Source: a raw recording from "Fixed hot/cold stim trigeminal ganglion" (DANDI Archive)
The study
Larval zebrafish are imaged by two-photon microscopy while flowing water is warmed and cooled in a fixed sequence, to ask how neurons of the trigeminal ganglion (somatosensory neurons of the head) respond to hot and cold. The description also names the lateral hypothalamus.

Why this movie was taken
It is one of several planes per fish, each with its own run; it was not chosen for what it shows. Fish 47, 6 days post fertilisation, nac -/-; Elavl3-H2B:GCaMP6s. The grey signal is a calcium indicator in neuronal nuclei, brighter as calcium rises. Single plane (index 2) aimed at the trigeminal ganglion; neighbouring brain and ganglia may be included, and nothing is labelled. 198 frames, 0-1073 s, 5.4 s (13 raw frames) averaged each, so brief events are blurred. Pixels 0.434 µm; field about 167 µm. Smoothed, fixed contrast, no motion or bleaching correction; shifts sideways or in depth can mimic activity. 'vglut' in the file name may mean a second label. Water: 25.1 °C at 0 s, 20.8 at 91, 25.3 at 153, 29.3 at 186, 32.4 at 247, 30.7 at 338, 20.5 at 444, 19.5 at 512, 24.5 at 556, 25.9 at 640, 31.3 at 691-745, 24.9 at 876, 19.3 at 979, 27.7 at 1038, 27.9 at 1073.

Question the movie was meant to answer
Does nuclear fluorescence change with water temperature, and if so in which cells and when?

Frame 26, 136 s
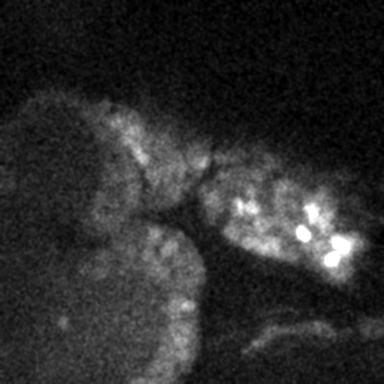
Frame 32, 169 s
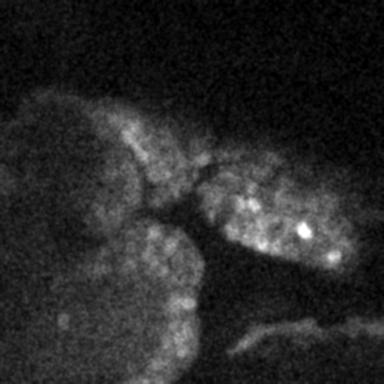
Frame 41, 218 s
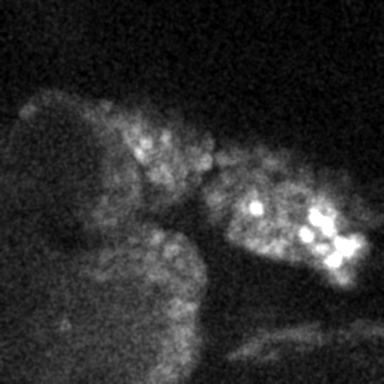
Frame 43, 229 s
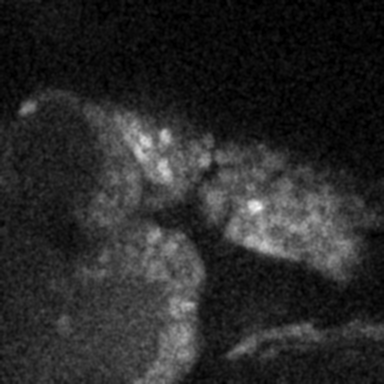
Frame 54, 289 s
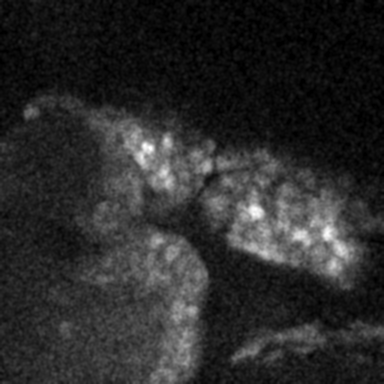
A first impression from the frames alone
A local group of ganglion neurons fires in repeated joint bursts that do not need tissue movement. Seen: about five nuclei or tight groups go from undetectable to very bright within one 5 s frame and clear in 5-15 s, at 136, 191, 218, 332, 577, 670, 708, 784 and 1013 s among others. Earlier notes put tissue movement below 0.1 µm at 289, 300, 332, 708 and 784 s, so these are not cells crossing the plane. Known: somatosensory neurons are not thought to excite each other strongly through synapses in the ganglion, so synchrony needs a shared stimulus or non-synaptic coupling. Inference: candidates are a shared skin field, a struggle, flow or pump pulses sensed by adjoining lateral line neurons, or gap-junction or glial coupling. The compact cluster at one end fits a separate ganglion or subtype.

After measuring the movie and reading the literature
Joint bursts in one zebrafish cranial ganglion
In four recordings from two of three young zebrafish, a compact group of cells in a sensory ganglion of the head repeatedly lit up together for a few seconds, more often in warm water, for a reason the recordings do not settle.

The cause could not be tested: there is no behaviour or pump record, no ganglion label, no paralysis and no unaveraged data. What follows separates what is seen from what is inferred.

Seen. At the lateral end of the larger ganglion, about eight nuclei brighten together. In 15 of 17 events at least three quarters take part. The same end bursts in planes 0 and 3 of this fish, and a comparable group in fish 45, giving 62 events in four of six movies and two of three fish. Synchrony is weaker in fish 45 (7 of 11 events; r 0.42 against 0.34), where the field also jumped. Plane 5 and fish 53 show no verified bursts, though the cells may lie out of plane.

Could processing have made it? Averaging 13 frames merges anything within 5.4 s, so 'joint' means within 5.4 s, and order is unknown. Averaging would also hide a twitch. Fixed contrast clips the peaks but cannot create them. My control nuclei were chosen for stability, so their steadiness is weak evidence. Focus shift is instead argued against by unchanged brain sharpness, a whole-tissue map in which almost only this region follows the bursts, and bursts from a dim baseline in three planes.

The first reader missed a warm bias: 2 events in 23 minutes below 24 °C against 2.1 per minute above 29.5 °C. It holds in three of four movies taken singly (z3 p = 0.076). It is a rate bias, as bursts do not follow the temperature trace.

Movement is mixed. At matched temperature, head jerk at onset is raised in all three burst-rich planes of fish 47 (p = 0.02, 0.003, 0.001) but not in fish 45 (p = 0.39), and 17 of 62 events show under 0.1 µm. Brain decorrelation is unchanged in three of four movies. The null did not match rate of temperature change. So the claim that bursts 'do not need tissue movement' is right against the optical artefact, but independence from behaviour is not shown.

Inferred. Self-generated movement acting on head mechanosensory neurons, possibly anterior lateral line, is the leading account at about one half. Irregular outside flow and intraganglionic coupling remain open; burst times do not repeat between runs, which excludes only tight locking.

The record is silent on this and no paper was found. The nearest paper opened, PMC10423815, shows evoked responses in these ganglia in paralysed larvae. The spontaneous joint bursts with a warm bias are what is left as new.

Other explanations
(a) Irregular outside flow, bubbles or vibration: 0.18. For: PMC10423815 reports two anterior lateral line cells answering water jets; outside flow could also jerk the head. Against: warm bias; no coincidence between runs. That test only excludes locking within a frame of the same run time, and the temperature timing itself differs between runs.
(b) Coupling inside the ganglion (gap junction, glia, vessel movement): 0.12. For: compact cluster, high r. Against: nothing requires it; the mouse case is tied to nerve injury. The co-bursting front-edge spot (r 0.71, 0.78, 0.45) sits at the tissue border and could itself be a movement effect, so it is weak evidence either way.
(c) Direct temperature sensing: 0.08. For: warm bias. Against: r of burst trace with temperature 0.05-0.26, gaps at steady warmth, two bursts near 21.5 °C.
(d) Central or efferent drive without mechanical feedback: 0.05. Not separable here.
(e) Focus or sideways shift making the signal: 0.04. For: jerk excess in fish 47; z3 decorrelation p = 0.03. Against: sharpness, pixel map, same end in three planes.
The remainder is unassigned.

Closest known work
Nearest, opened: PMC10423815, two-photon calcium imaging of zebrafish anterior lateral line and trigeminal ganglia. Same: neighbouring ganglia between eye and ear; lateral line cells respond to touch, two to flow, some active spontaneously. Differs: paralysed 4 dpf larvae, imposed stimuli, no temperature. Left as new: repeated joint bursts of a compact group, with a warm bias, without a known imposed touch or jet.
PMC6947483 (opened): motor efference suppresses some hair cells in the trunk lateral line of paralysed or relaxed-mutant zebrafish; suppression, not bursts.
PMC8794055 (opened): Xenopus anterior lateral line nerve, spontaneous afferent discharge, efferents firing with swimming.
PMC12140901 (opened): clustered firing of adjacent mouse DRG neurons linked to vessel movement after nerve injury.
PMC5985529 and PMC8044000: tried, not available; leads only.
All were read in passages, not in full.

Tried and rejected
Rejected: focus or drift as the source of the signal; locking of bursts to a fixed run time; simple temperature coding.
Came out against my reading: jerk excess in fish 45 (p = 0.39; step test p = 0.86); brain decorrelation at onset (p = 0.37, 0.11, 0.30; only z3 0.03); temperature bias in z3 alone (p = 0.076); pairwise r in fish 45 (0.42 vs control 0.34) and participation there (7 of 11); 17 of 62 events with jerk under 0.1 µm; no verified bursts in 2 of 5 other movies.
Weak by design: control nuclei selected for being stable; the three fish-47 movies are not independent animals; jerk null not matched for temperature slope; first registration contaminated by slow drift.
Could not be run: onset order, tail or pump alignment, paralysis, flow at constant temperature, ganglion label.

